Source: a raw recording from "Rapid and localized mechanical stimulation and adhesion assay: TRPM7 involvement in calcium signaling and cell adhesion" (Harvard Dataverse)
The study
The authors vibrate the gel beside single human umbilical vein endothelial cells (HUVECs) with a glass probe and follow intracellular calcium. One series varies gel coating; the other, including this movie, compares TRPM7 siRNA with non-targeting siRNA. TRPM7 is an ion channel with a kinase domain.

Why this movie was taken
It is one of many single-field recordings collected to compare conditions, not chosen for what it shows. This is a non-targeting siRNA control, electroporated 2 days earlier, on fibronectin-coated 20 kPa polyacrylamide at 37 °C. Left: DIC. Right: same field, YPet/ECFP ratio of the Cameleon calcium sensor (higher = more calcium); log colours: blue ≤1.5, cyan 2.0, green 2.7, yellow 3.7, red ≥5. Brightness follows sensor fluorescence; colour in dim areas is unreliable. 40x widefield; pixel size not recorded (about 0.4 µm, inferred). 37 unevenly spaced frames, 0–832 s: every 30 s in frames 1–6 (0–150 s), about 6 s in frames 7–21 (263–352 s), then 30 s. The stimulus (about 207 Hz, brief) falls in the 150–263 s gap and is not filmed; probe position is not logged. Channels smoothed, background-subtracted and aligned; no bleach or drift correction.

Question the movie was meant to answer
Does the calcium ratio in this control cell differ before and after the vibration and, if so, where and when?

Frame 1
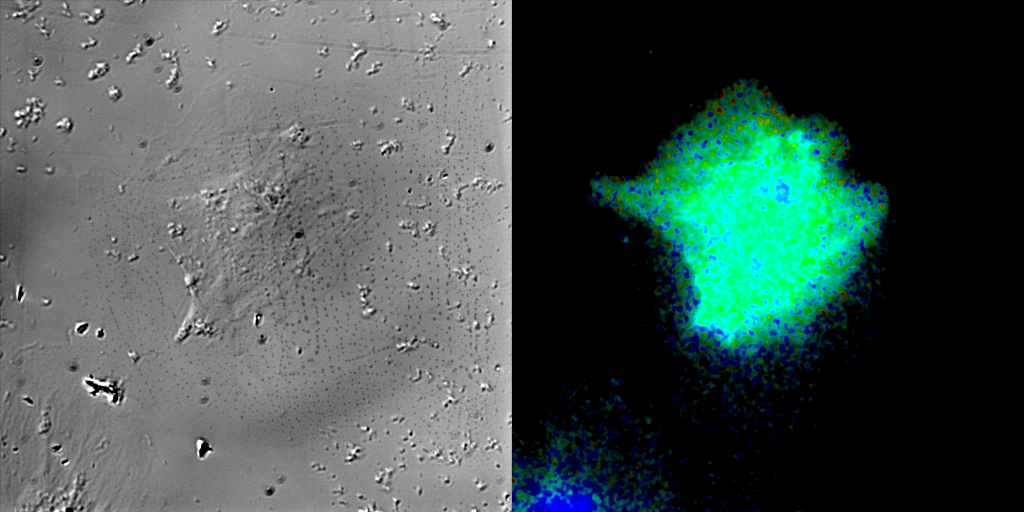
A single, well-spread endothelial cell sits at calcium rest, holding its cytosol low by pumping calcium out across the plasma membrane and into the ER. Cameleon reports that balance: when calcium binds its calmodulin, the sensor folds, energy transfer from ECFP to YPet rises, and so does the ratio. Here the ratio is about 2.0–2.7 and nearly even through the thick cell body, with no wave or hot spot, although one frame cannot exclude slow oscillation. The speckled extremes in the thin margins reflect too little sensor, not local calcium signals.

The cell grips fibronectin, presumably through integrins linked to actin, and its broad lamella, pointed process and concave edge suggest tension against the gel. Vibration should load those attachments; in endothelium generally, force can open membrane channels and trigger IP3-driven ER release. TRPM7 is the candidate under test, and non-targeting siRNA should leave it in place here.

One small perinuclear patch reads lower, about 1.7, and coincides with a granular cluster in DIC; autofluorescent vesicles or sensor-excluding organelles probably explain it better than a calcium sink. A second cell at the field's edge reads at or below 1.5, but its signal is weak and may be largely autofluorescence.

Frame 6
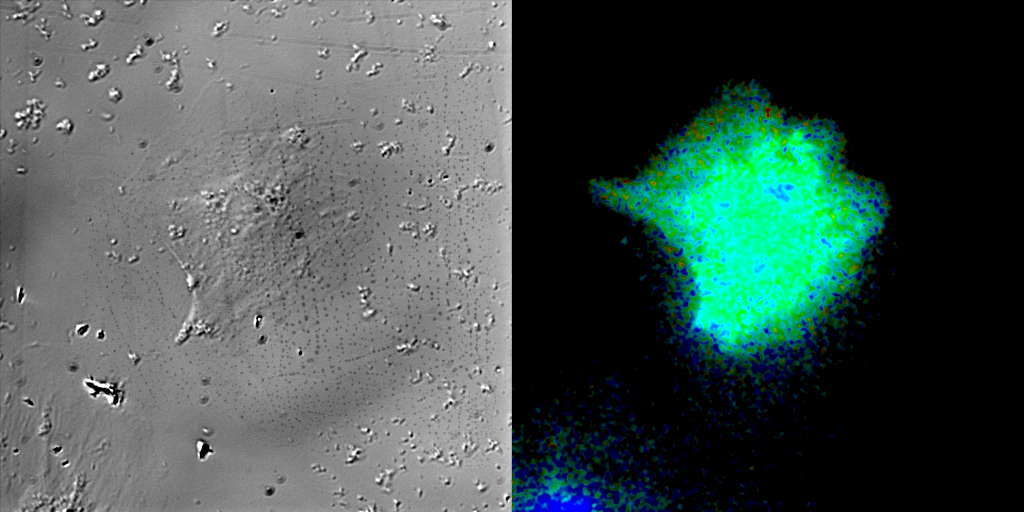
The endothelial cell holds its calcium set point throughout the baseline. Across six frames the Cameleon ratio in the thick body stays near 2.0–2.5, its median never leaving 2.21–2.26, with no wave, local rise or drift. By the stated 30 s schedule this sixth frame falls at about 150 s, not 116 s, making it the last view before vibration. Leak and extrusion probably balance, with pumps returning calcium to the ER and outside as fast as it enters. That weakens the slow-oscillation possibility raised earlier, though a spike lasting only seconds could fall between frames.

The low-ratio perinuclear patch persists beside the granular cluster, flickering in outline but not spreading, which fits an organelle or autofluorescence effect better than a calcium event. The cell also keeps its lamella, process and concave edge, so its main adhesions hold. Only the bright nodule on the strand along the concave edge creeps inward, by a little under 1 µm at the inferred pixel size, as expected of an edge under slow actomyosin tension. This steady state is the reference for judging any later rise.

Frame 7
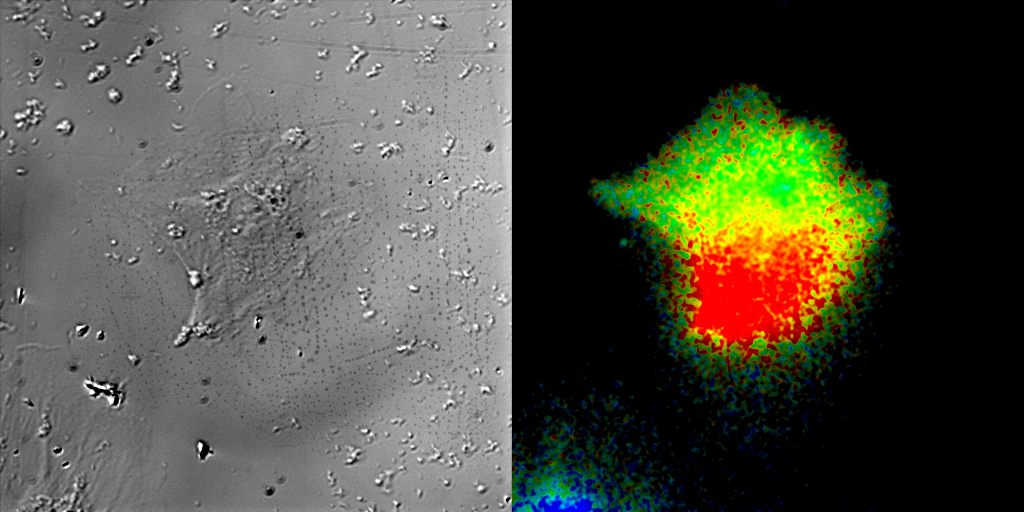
The endothelial cell has broken from its resting set point and is flooding its cytosol with calcium, most strongly at one end. By the stated schedule this is about 263 s, the first view after the unfilmed vibration. Cameleon reads 5 or more, at the top of the scale, beside the concave edge and its lower corner, then grades to about 2.6–3.1 around the granular cluster, still well above baseline there.

Diffusion would blunt such a slope, so calcium is probably still entering or being released at the high end. In vibrated HUVECs, whole-cell responses need influx through stretch-activated channels, then PLC and IP3-driven ER release (PMC3203865); the frame cannot separate these or show which way the signal travels. The faint neighbour also reads higher (about 1.75 to 2.1 in its dimmer part), favouring a shared stimulus over spontaneous firing, though its signal is weak.

The perinuclear patch rose too but stays lower than its surroundings. The edge moved: the nodule on the concave strand sits about 1.7 µm nearer the cell body, and a fan of fibres runs from it, while gel particles stay put and equally sharp. The edge was probably pulled in by contraction or slipped under load.

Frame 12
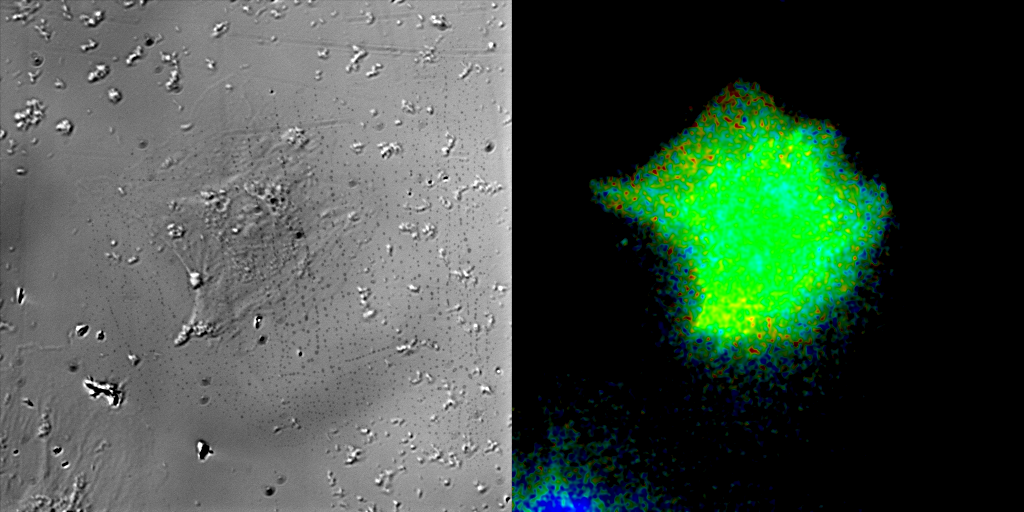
The endothelial cell clears most of its calcium load, leaving one warm corner. By the stated schedule this takes about 32 s (roughly 263–295 s), not 115 s. First, the far half briefly rises to about 3.4–3.7 while the clipped zone (5 or more) shrinks, so calcium, or a messenger such as IP3, is probably spreading away from the concave-edge end, by diffusion or ER release. The whole body then falls, quickly at first and more slowly as it reaches about 2.6–2.7, with SERCA and plasma-membrane pumps outrunning the source. It has shed about three-quarters of its excess but is still nearly a fifth above baseline.

The high zone retreats into the lower corner, at about 3. Residual entry or slower extrusion there would explain this, and the corner is probably near where the signal began. The weak neighbour stays raised until about 281 s, when this cell is already falling, so it probably answered on its own rather than by stray light. The cell keeps its outline and recovers, arguing against a lasting membrane tear; a quickly resealed wound remains possible.

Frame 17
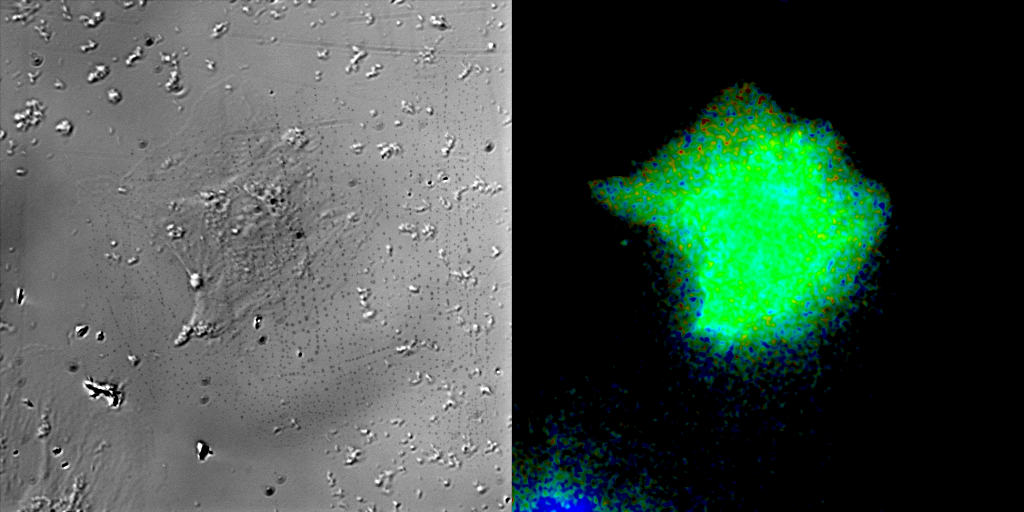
The endothelial cell clears most of the calcium it still holds, and the corner that lagged behind catches up with the rest. By the stated schedule this takes about 32 s (roughly 295–327 s). Cameleon in the corner eases from about 2.9–3.0, the high zone shrinking toward the cell edge over the first half, then merges with the body at about 2.45–2.5. Bleaching alone would not erase this local difference, so the corner really lost its excess. The whole body nevertheless remains about 11% above its 2.23 baseline, a small leftover probably kept up by residual entry or slow final pumping.

Any extra entry or release in the corner has therefore probably shut down or fallen below what SERCA and plasma-membrane pumps can remove, and diffusion into the body would help level the gradient. This weakens the idea of a persistent local leak; a brief opening or quickly sealed wound still fits. No second wave appears, and the outline holds. One control cell cannot show whether TRPM7 contributed.

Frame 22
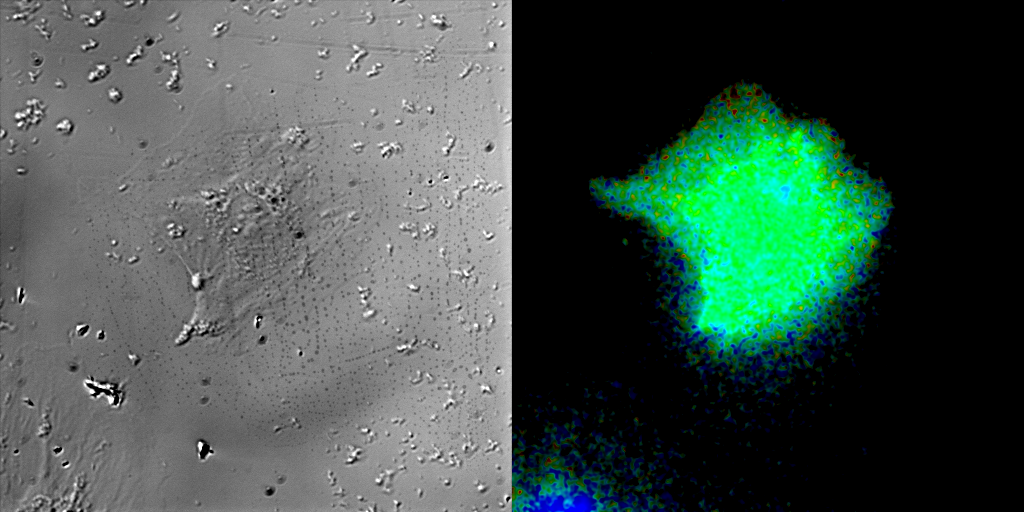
The endothelial cell settles slowly toward its resting balance, with extrusion now only slightly ahead of leak. By the stated schedule this covers about 55 s (roughly 327–382 s), not 115 s. Cameleon eases from about 2.48 to 2.40 through the thick body, still about 8% above the filmed baseline, and the corner by the concave edge does not warm again. The slow tail exceeds the baseline's frame-to-frame scatter, so it probably reflects the last of the excess being pumped away, although slow bleaching could add to it. The thin lamella by the pointed process looks warmer for several frames and then fades, but the sensor is too dim there to call it a calcium signal.

Without a second wave, the response so far is one transient rather than a train of oscillations. Its trigger has probably ended; store-operated entry refilling the ER could contribute to the small remaining elevation. The perinuclear patch stays low. The concave edge has not sprung back: its nodule remains displaced toward the cell body and the fibre fan stays visible, so the tension or slippage that moved it has not reversed.

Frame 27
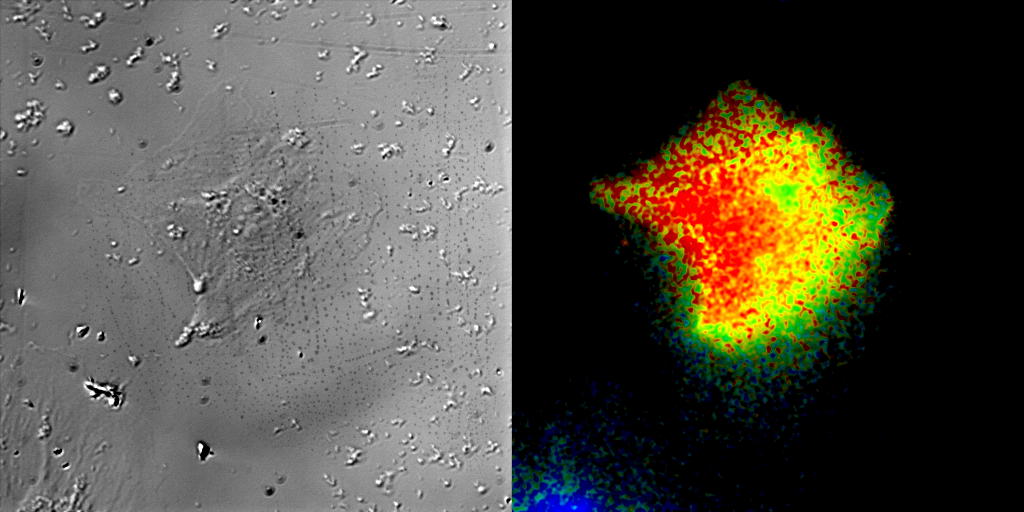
The endothelial cell, after a long near-rest, fires a second, nearly cell-wide calcium rise. By the stated schedule this interval covers about 382–532 s: Cameleon eases from about 2.4 to 2.3, then jumps between views 30 s apart with no local rise seen beforehand. It reads nearly 5 near the base of the process and upper concave edge, grading to 3.7–4 on the far side. The lower corner, which stayed high longest before, is only about 4, so this event probably starts elsewhere, though one view cannot show its direction.

The earlier reading of one finished transient now needs revising. A rise this long after vibration probably reflects IP3-driven release from a refilled ER, with or without channel entry, either delayed or spontaneous. The weak neighbour, which warmed with the first rise, stays low now, so this event seems private to this cell rather than a shared stimulus or field-wide artefact.

The cell has also begun to change shape. A rounded lobe of the far lamella, across the cell from the concave edge, has drawn in by about 2 µm by 502 s, before the second rise, while the concave-edge nodule creeps on by about 1 µm. Slow contraction or weakened adhesion would explain this, and could itself strain channels.

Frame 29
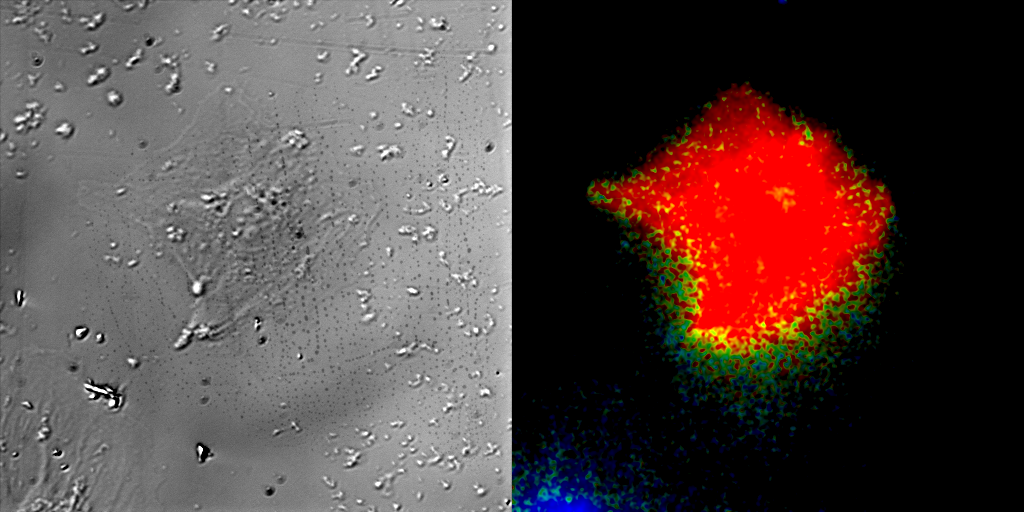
The endothelial cell's second calcium rise spreads to the whole cell and stays there, already exceeding the first in reach and in time at high level. By the stated schedule this covers about 532–592 s. Within 30 s the far half climbs from about 3.7–4 to 5 or more, so the signal that began high near the process base and concave edge has crossed the body. Thirty seconds later the ratio is still clipped over about 85% of the thick body, hiding its true peak and any small decline.

The first rise had largely cleared within a similar interval. Source flux therefore probably still matches or exceeds pumping, through sustained channel or store-operated entry, continued ER release, or slowed extrusion; a brief store release alone now looks less likely. Damage or light stress remains possible, though the retained sensor and attachments argue against gross rupture. The perinuclear patch rises to about 4–4.5 yet stays lower than its surroundings. The neighbour remains low, so the drive is confined to this cell. The far lobe stays drawn in. Body fibres sharpen only as much as particles on the bare gel, so a focus change explains them and no contraction can be read from it.

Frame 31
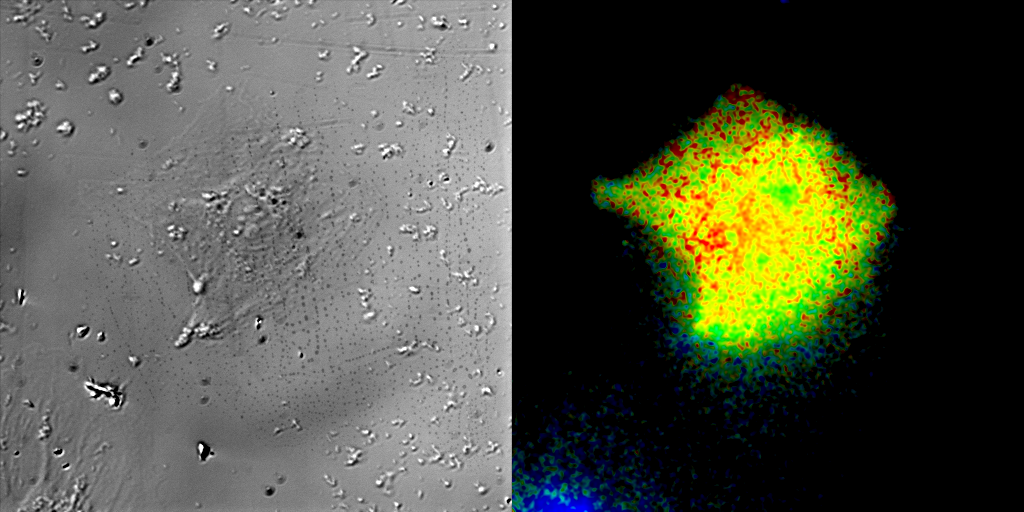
The endothelial cell begins to clear its second calcium load, with pumping now outrunning the source throughout the body. By the stated schedule this covers about 592–652 s: Cameleon comes off its ceiling to about 4.5 after 30 s, then reaches about 3.7. It is still well above rest after 60 s, whereas the first rise was nearly as far down in about half that time. Residual entry or ER release probably keeps opposing SERCA and plasma-membrane pumps, though a larger starting load or slowed pumps could also delay recovery.

The fall is nearly cell-wide, so the source is weakening globally. A modest excess, about 4, remains beside the concave edge and process base, while the lower corner is about 3.6 and the lower margin about 3.3–3.5. That corner cleared last the first time, so the slow-clearing site is not fixed. Reversibility argues further against lasting rupture. The perinuclear patch falls to about 2.8–3, still below its surroundings. The far lobe has now drawn in by about 3 µm in all, continuing a retraction that began before this calcium rise, so the rise did not start it but may help sustain it through myosin.

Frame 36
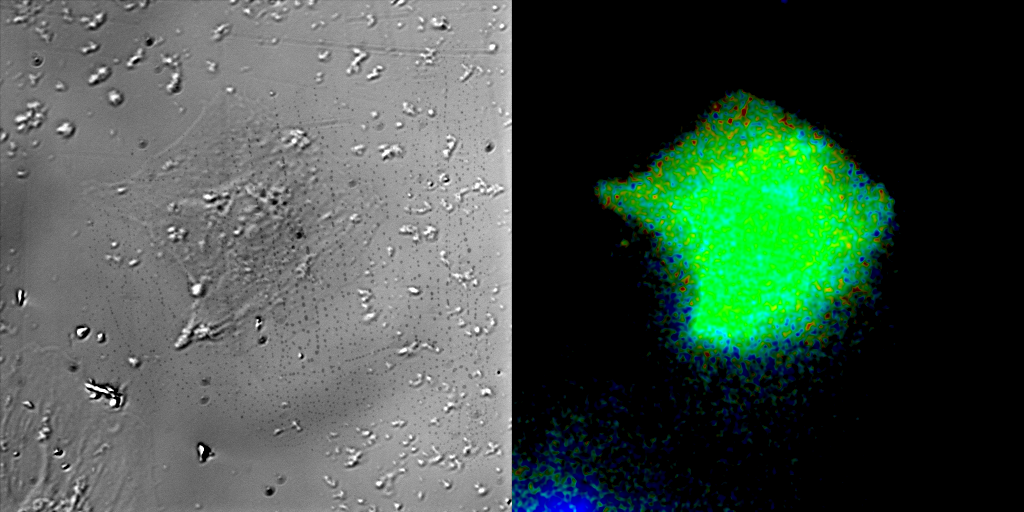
The endothelial cell holds a raised calcium level a little longer, then clears most of its second load and settles toward rest. By the stated schedule this covers about 652–802 s. Cameleon slips only slightly, from about 3.7 to 3.6, over the first 30 s, drops to about 2.85 over the next 30 s, then eases to about 2.6, still some 16% above the original baseline. A pause followed by a steep fall is unlike simple pumping of a fixed load. Channel entry or ER release probably nearly balanced SERCA and plasma-membrane pumps, then weakened sharply. A nonlinear sensor could exaggerate the step, although the pause sits below the sensor's highest readings.

The excess beside the concave edge disappears with the body-wide fall, and the lower corner does not lag, so neither site keeps a detectable leak. Near-recovery argues further against lasting damage. The outline is not unchanged, however: the far lobe has drawn in by 3–4 µm and its margin has straightened, while the nodule on the concave strand slides partway back outward, by about 1 µm, as though that edge were losing tension. The cell thus showed two rises after vibration and none in the filmed baseline, but the late second rise could still be spontaneous.

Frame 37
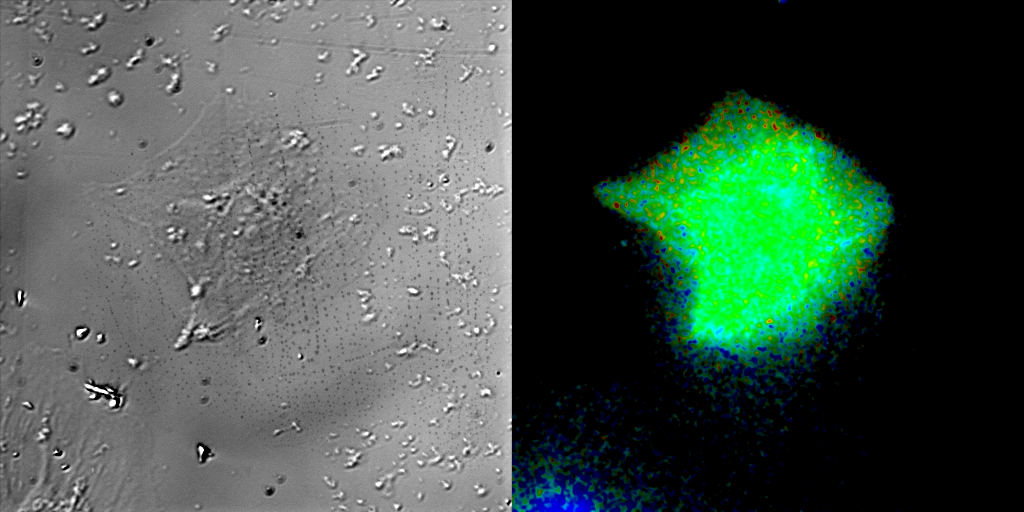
The endothelial cell is still easing toward rest, with pumping slightly ahead of leak. Cameleon reads about 2.5 through the thick body, down from about 2.6 in the previous view but still about 13% above the filmed baseline of 2.23. Neither the concave edge nor the lower corner warms again, so no third rise is under way. The perinuclear patch remains lower than its surroundings, as it did before vibration. The attachments at the process tip and corner hold, while the far lobe stays drawn in by 3–4 µm.

For this control cell, calcium did differ after vibration: a first rise, strongest near the concave edge, was already present when filming resumed and lost most of its excess within about a minute, and a larger, slower, cell-wide rise began about four minutes later. Both reversed almost completely. The first fits a mechanical trigger, probably channel entry amplified by ER release, and the weak neighbour's rise at the same moment supports that. The link for the second is weaker, since the neighbour stayed low and the 150 s baseline is too short to exclude spontaneous firing. TRPM7's part needs the knockdown comparison.

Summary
This well-spread endothelial cell keeps cytosolic calcium low by balancing leak against pumping into the ER and out of the cell. Cameleon's body median stayed at 2.21–2.26 through the filmed baseline (0–150 s). At 263 s, the first view after vibration, the cell was already flooded, reading 5 or more beside the concave edge and lower corner, and a nodule on that edge had shifted about 1.7 µm toward the cell body. The excess spread across the body while pumps cleared it; the corner lagged until about 326 s, with the cell still 11% above baseline, falling to 4% by 502 s. At 532 s a second rise appeared, starting high near the process base and upper concave edge. It filled the cell, stayed clipped to 592 s, paused at about 3.6 (652–682 s), fell to 2.85 by 712 s, and ended 13% above baseline at 832 s. Meanwhile a lobe of the far lamella drew in by 3–4 µm, starting before the second rise. In other vibrated HUVECs, whole-cell rises need stretch-activated entry plus PLC and IP3-driven ER release (PMC3203865); this movie cannot separate them. Near-recovery argues against lasting rupture.

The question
Yes, the ratio differs, but the movie answers only partly. Frames 1–6 (0–150 s) show a flat baseline. Frame 7 (263 s) shows the first rise, strongest at the concave edge and lower corner, largely gone by frame 17 (326 s). Frames 27–31 (532–652 s) show a larger, nearly cell-wide rise, near but not fully at rest by frames 36–37 (802–832 s). Vibration probably caused the first: the weak neighbour's ratio rose at the same time, and three other control cells also rose after vibration, one only after its second stimulus. Its onset and direction relative to the probe are unknown, because the stimulus fell in the unfilmed 113 s gap. The second, about four minutes later, was private to this cell and may be delayed or spontaneous. Clipping hides both peaks, and one control cell cannot reveal TRPM7's role.

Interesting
1. The second rise was larger and longer than the first, with a pause in recovery. This could mean refilled stores plus sustained channel entry. None of three other control cells showed such a late second rise, although only one was followed much longer than five minutes. I am confident of the time course but unsure of cause and link to vibration. Test with longer baselines, unstimulated cells, calcium-free medium, and IP3-receptor or Orai inhibitors.

2. The last region to clear changed: the lower corner lagged first, whereas the concave edge and process base held the later excess (652–682 s). The calcium source may move, rather than sit at one fixed adhesion. Moderately sure; clipping and 30 s sampling hide the second origin. Test with faster, wider-range imaging while moving the probe and labelling adhesions and ER.

3. The cell changed its grip: the concave-edge nodule jumped inward across the vibration, crept on, then slid partway back, while the far lobe drew in from about 400 s onward. Slow myosin contraction or adhesion loss may have strained channels and helped set off the second rise. I am confident of the movements, which exceed stage drift, but not of the link; the order fits, yet one cell cannot prove it. Test with traction-force imaging of gel beads, a myosin inhibitor, and labelled adhesions.

